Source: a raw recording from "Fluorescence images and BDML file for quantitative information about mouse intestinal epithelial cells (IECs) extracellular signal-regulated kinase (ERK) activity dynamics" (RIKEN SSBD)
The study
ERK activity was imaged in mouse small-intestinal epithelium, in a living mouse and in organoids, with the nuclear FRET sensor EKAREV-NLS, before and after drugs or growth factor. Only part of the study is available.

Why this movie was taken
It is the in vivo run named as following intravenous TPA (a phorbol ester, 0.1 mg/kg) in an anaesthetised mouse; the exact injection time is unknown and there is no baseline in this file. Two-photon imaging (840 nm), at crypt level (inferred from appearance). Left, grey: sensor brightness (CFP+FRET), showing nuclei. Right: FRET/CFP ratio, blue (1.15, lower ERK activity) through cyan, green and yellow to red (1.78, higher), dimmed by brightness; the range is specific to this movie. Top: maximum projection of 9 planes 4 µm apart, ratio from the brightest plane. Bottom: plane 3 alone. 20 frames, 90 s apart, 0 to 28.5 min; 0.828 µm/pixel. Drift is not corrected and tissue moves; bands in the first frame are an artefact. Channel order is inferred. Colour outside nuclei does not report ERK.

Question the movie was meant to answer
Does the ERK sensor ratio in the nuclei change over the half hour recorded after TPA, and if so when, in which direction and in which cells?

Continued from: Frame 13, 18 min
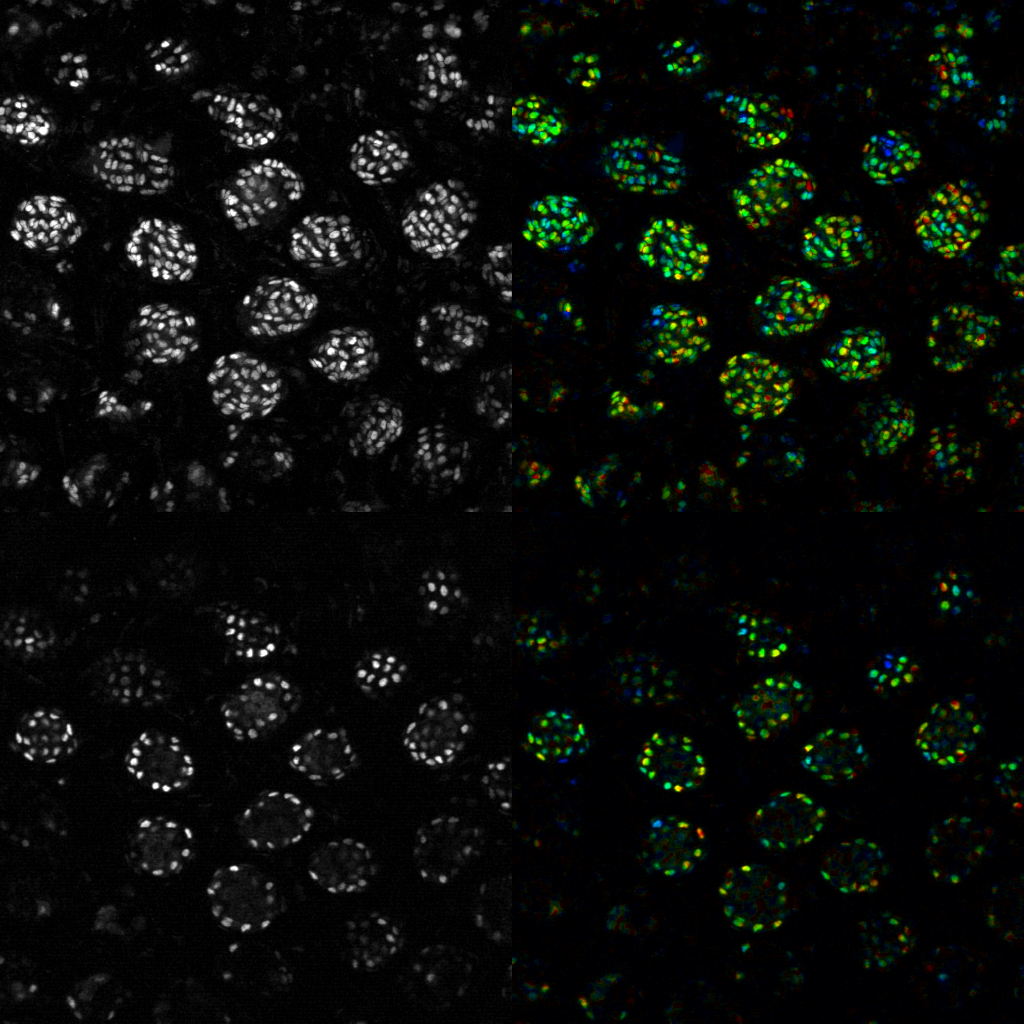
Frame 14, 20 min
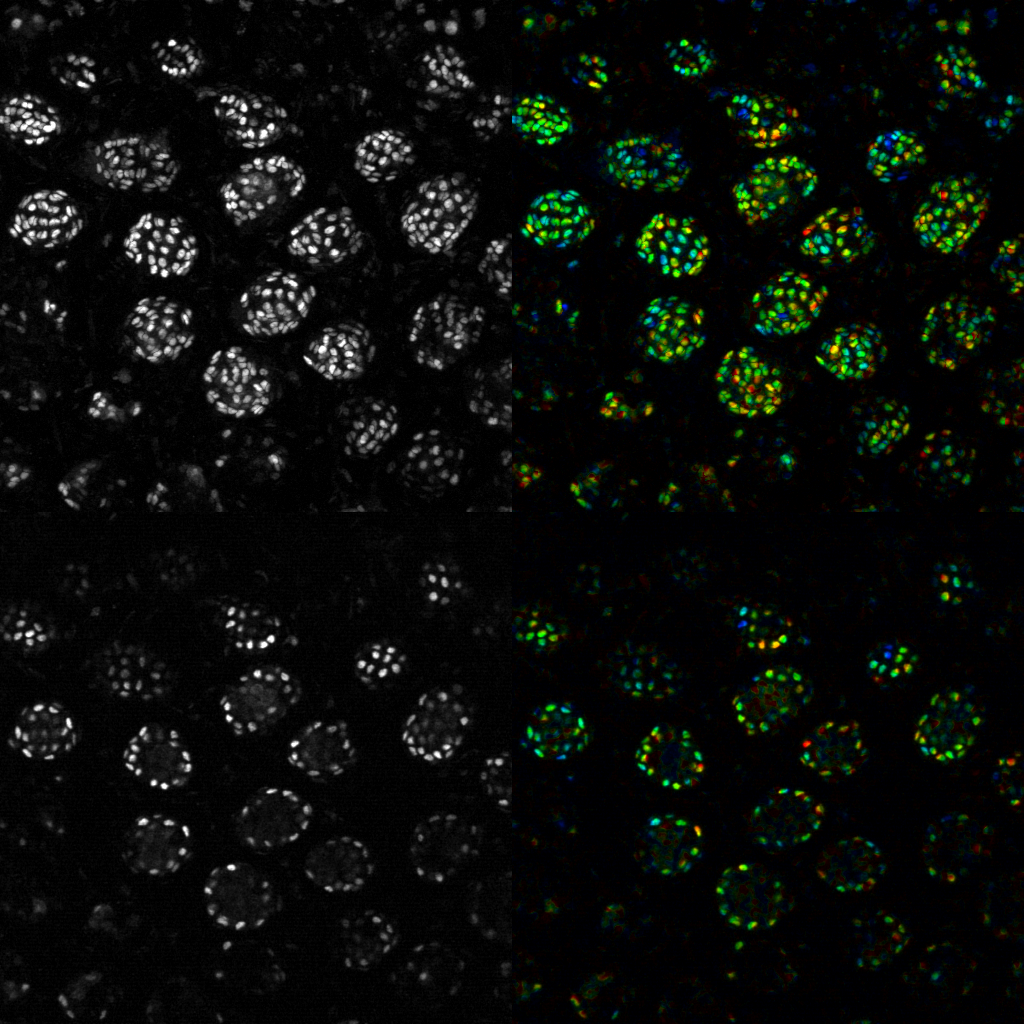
ERK activity stays on its raised plateau, with crypts shifting in both directions rather than together. The high lower-central crypt shows more upper-range nuclei in the projection, but its single-plane ring does not, so this is not a secure rise. The crypt right of centre shows a stronger high group along one edge in both views; that edge has read higher than the opposite side since the first time point, so this strengthens a standing contrast rather than creating one. The broad upper-left crypt keeps its late gain, though it still holds some low nuclei.

Nuclei are better separated than at 18 min because the tissue moved less during this stack, yet low and high neighbours remain side by side. The small upper-right crypt keeps its low group, and the upper-central crypt has low nuclei on one side and high ones on another, in both views. Motion blur alone therefore does not create the mosaic. Sustained PKC input probably still balances phosphatases and feedback, with each cell fluctuating around its own level.

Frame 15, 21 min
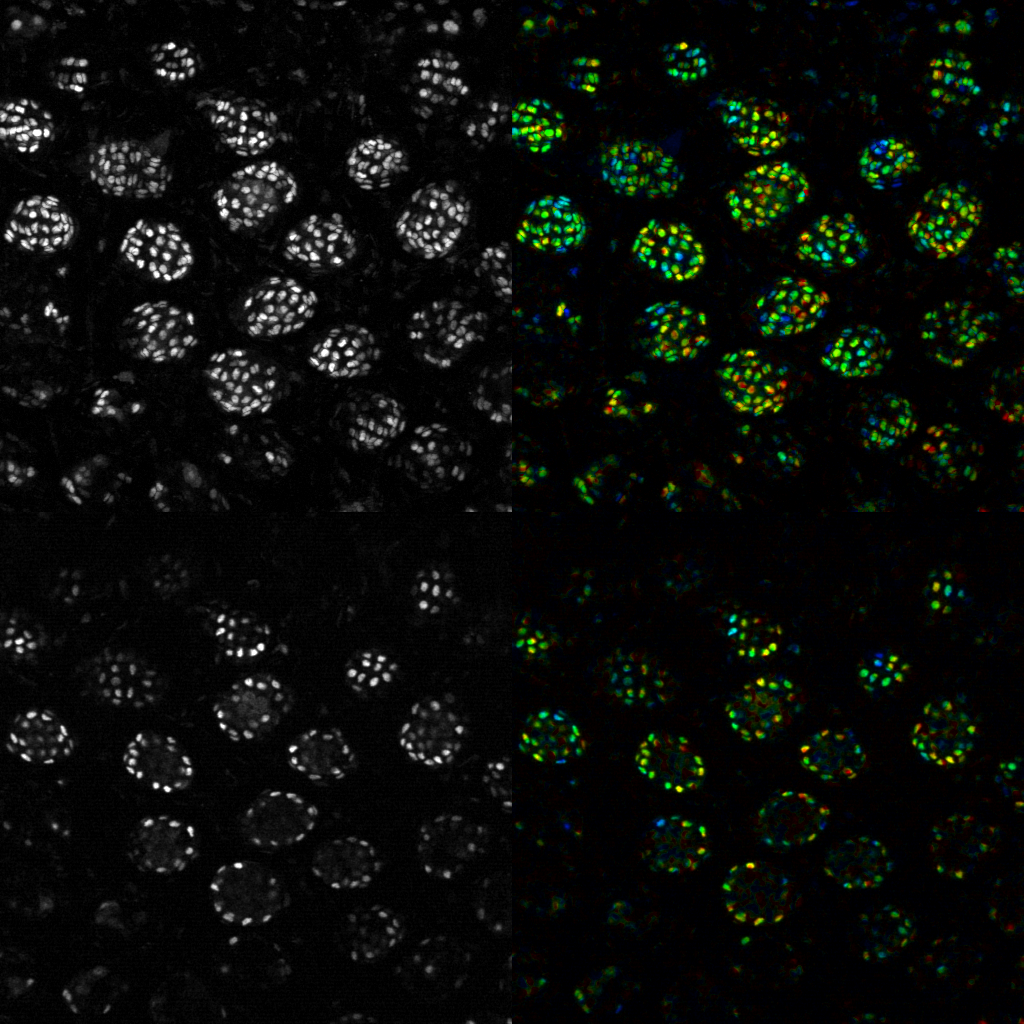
ERK activity remains on its raised, uneven plateau, with no shared rise or fall over this interval. The left-central crypt's single-plane ring becomes more uniformly intermediate to high, though the whole crypt changes only slightly. The crypt right of centre loses some of its highest nuclei along one edge, but that edge still reads higher than the opposite side, so only the extra gain at 20 min was brief.

The small upper-right crypt still holds low nuclei beside intermediate ones, and the broad upper-left crypt remains comparatively low. The upper-central crypt keeps its low-to-high contrast, though its lowest nuclei are less prominent. Persisting differences alongside small opposing shifts fit a sustained input, probably through PKC, with phosphatases and feedback setting each cell's level. The crypts have slid and tilted slightly, so most cells cannot be securely matched, but small constellations, such as the low group of the small upper-right crypt, keep their arrangement and can be recognised from one time point to the next.

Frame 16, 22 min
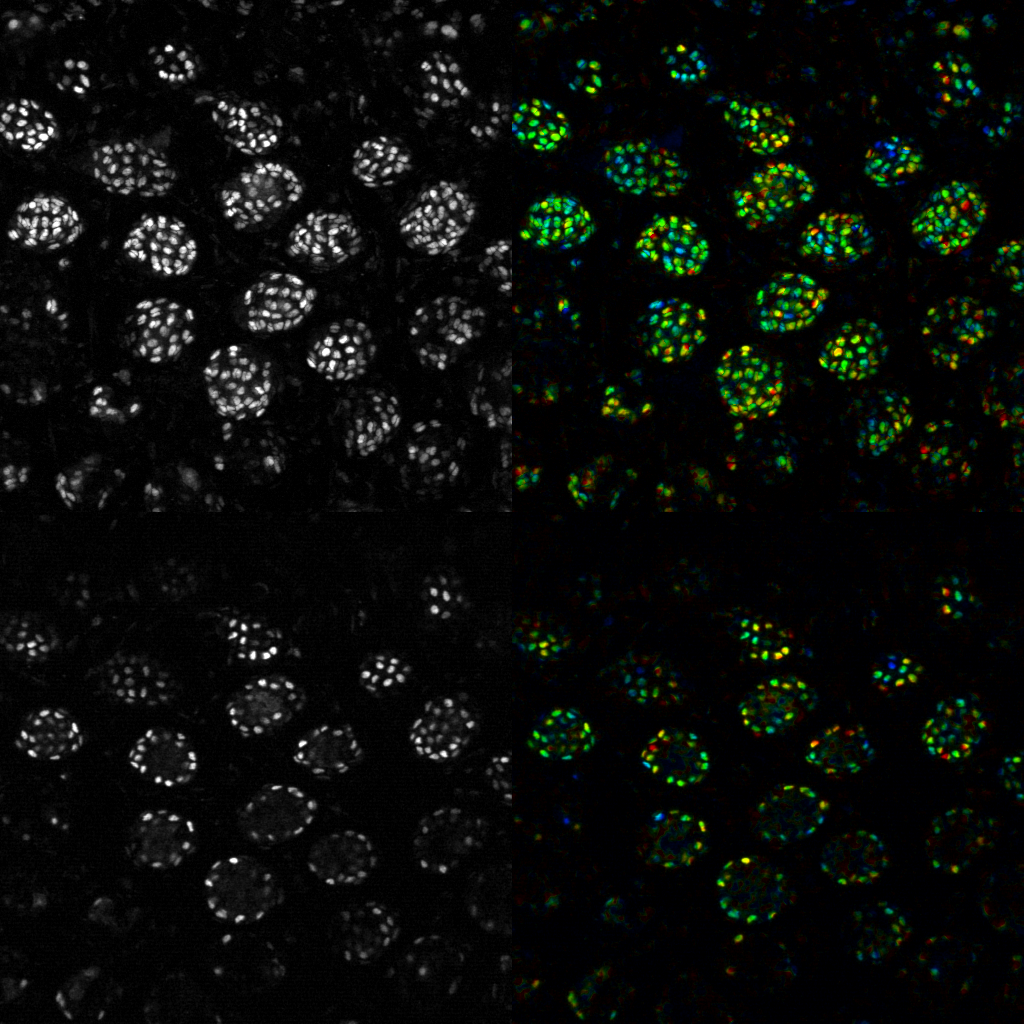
ERK activity holds its raised, uneven plateau, with crypts again shifting in opposite directions. The crypt to the right of the high lower-central crypt, among the lowest at 2 min, reads slightly higher; it had already lost most of its very low nuclei by about 9 min, and its single-plane ring hardly follows, so this is a small, provisional addition. The high lower-central crypt loses some of its highest nuclei, and the left-central crypt slips slightly.

The high edge of the crypt right of centre is stronger again in the single plane, as expected for a standing local group of more active cells whose members fluctuate or move in and out of the sampled depth. In the upper-central crypt, the side that has been low since the start now reads low-to-intermediate in both views, perhaps a late local gain. The small upper-right crypt keeps its low group. Such separate shifts look like individual cells fluctuating under sustained input, probably PKC, rather than a second response or recovery.

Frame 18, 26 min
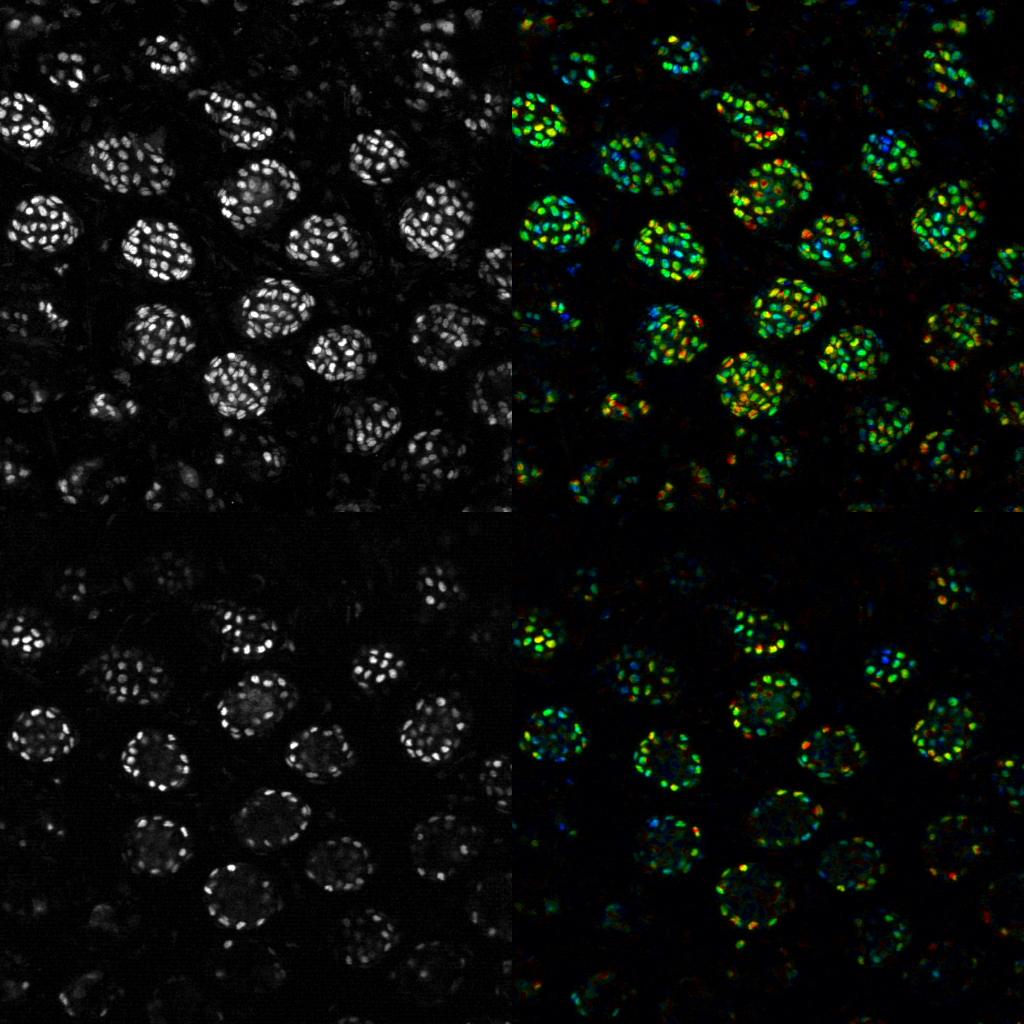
ERK activity stays on its raised, uneven plateau, with no shared fall almost 26 minutes into the recording. The high lower-central crypt regains upper-range nuclei in both views, and the central crypt gains some mainly in the projection; both had dipped, so these look like returns within their usual range. The crypt to the right of the lower-central one keeps its raised, intermediate level with small ups and downs.

Local contrasts last better than these crypt-wide shifts. High nuclei stay along the same edge of the crypt right of centre, where they have been since the first time point, favouring a local group of active cells over chance sampling. In the crypt below the left-central one, the high side has also persisted, but a low-side nucleus that looked intermediate around 9–14 min is low again, perhaps a transient response in one cell, although a change of plane could do this. The small upper-right crypt keeps its low group. Cells probably hold different set points under sustained PKC input, although fixed differences in depth or tilt could contribute.

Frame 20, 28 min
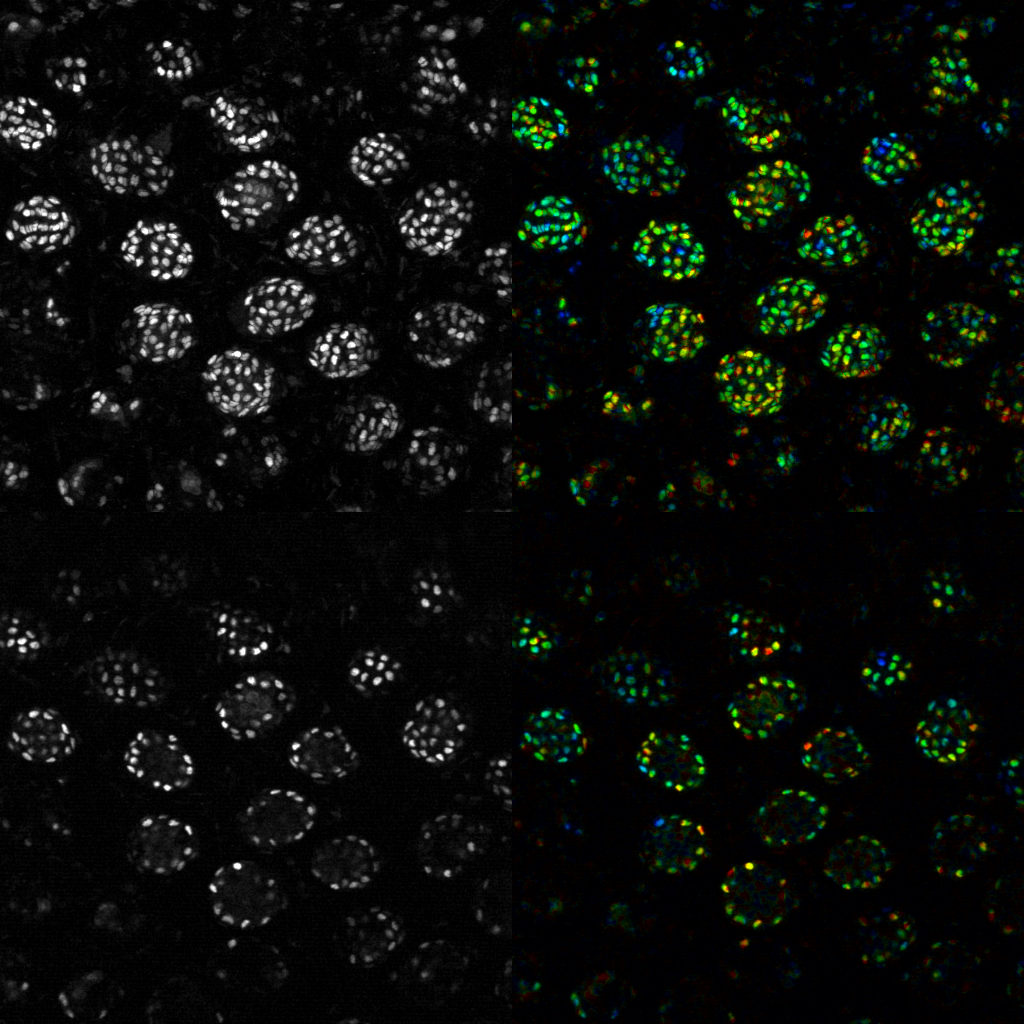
ERK activity ends the recording on its raised, uneven plateau, with no shared return toward the starting pattern. The central crypt loses some upper-range nuclei in the projection but not in its single-plane ring, and the high lower-central crypt stays high. The small top crypt slips back somewhat over the last two time points, but other crypts do not follow, so this is not convincing recovery.

Local contrasts persist: high nuclei remain along the same edge of the crypt right of centre, and the crypt below the left-central one keeps low and high nuclei on opposite sides. The small upper-right crypt's low group is less prominent at 27 min in the projection but still present, and is clear again now.

Overall, ERK activity rose between about 2 and 8 min, fastest up to 4.5 min and most in crypts that started low, then held for 20 minutes while the slowest crypts crept up. Sustained PKC input against phosphatases and feedback probably explains this, but without a baseline or vehicle control TPA's role remains inferred.

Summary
The crypt epithelium is a one-cell-thick renewing layer in which ERK, driven through Ras, Raf and MEK, supports proliferation (known from other work). Nuclear EKAREV-NLS reports the balance between ERK and opposing phosphatases. TPA should activate protein kinase C, which can feed into this pathway without added growth factor.

At 0 min, ERK activity was a mosaic: several crypts were mostly low, while the lower-central crypt was already higher. Nothing tissue-wide was clear at 2 min. At 3 min almost every crypt rose; about three quarters of the whole increase was complete by 4.5 min, and a raised, uneven plateau was reached by about 8 min. The slowest crypts, the broad upper-left and small top ones, kept creeping up until about 14–18 min. Low-starting crypts gained most, so crypt differences narrowed without disappearing, and the ranking largely survived. From 8 to 28 min, crypts fluctuated separately with no shared fall. Sustained PKC input against phosphatases and feedback could produce this plateau, but the movie shows neither PKC nor feedback. The epithelium kept moving, so only a few cells could be recognised throughout.

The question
Yes for the change, no for its cause. The average nuclear ratio rises from about 1.33 to 1.46, mainly between 2 and 8 min, and then holds to 28 min. The 2, 3, 6 and 8 min frames show the rise; 14, 21 and 28 min show that it persists. The far-left crypt and the crypt just right of the lower-central one, both largely low at first, show the gain well. The broad upper-left crypt responds slowly, the high lower-central crypt gains little, and the small upper-right crypt retains low nuclei among responding neighbours. Cell types are not identified.

Depth and bleaching are unlikely to explain the rise: sensor brightness is maintained, and the same nuclei compared at similar depth at 2 and 14 min mostly read higher. Without a pre-injection baseline, injection time or vehicle control, however, the movie cannot show that TPA caused it. The earliest time points may also already include some response. For comparison, TPA painted on mouse skin raised ERK activity gradually, to a plateau after about 6 h [PMC4337632]; any response here would be far faster, as delivery through the blood might allow.

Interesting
1. Whole crypts start at different ERK levels and then partly converge: the spread between crypts falls by about a third, after briefly widening at 3 min because the lowest crypts lag. Each crypt may have its own niche input, with PKC adding most where activity is low; a ceiling in the pathway or sensor could look similar. Fairly sure of the pattern, unsure of the cause. Test: record a baseline, give vehicle or TPA with a PKC or MEK inhibitor, and compare each crypt's change at matched depth.

2. Low or high nuclei form local groups that are already in place at 0 min and mostly outlast the rise. In the small upper-right crypt, a few nuclei stay near the bottom of the range for 28 min while their neighbours climb; the crypt right of centre keeps a high edge. Other low groups do change: the upper-central crypt's low side gains late, and a nucleus on the low side of the crypt below the left-central one seems to rise around 9–14 min and fall back. Cell type, related cells or local niche signals could set these differences. Small rises in the lowest nuclei could be hidden below the displayed range. Fairly sure of the standing groups, unsure of the cause. Test: motion-corrected tracking, then staining the same crypts for Paneth and stem-cell markers, or lineage tracing.

3. A small cluster between crypts, toward the lower left, reads intermediate to high from 0 to 28 min and shows little of the early rise. Stromal or immune cells there may keep ERK active; in inflamed mouse intestine, neutrophils moving between crypts have high ERK activity [PMC6387119], but this cluster stays put. The grazed end of another crypt and autofluorescence are real alternatives. Low confidence. Test: image sensor-negative mice, stain for immune and stromal markers, and inhibit MEK.

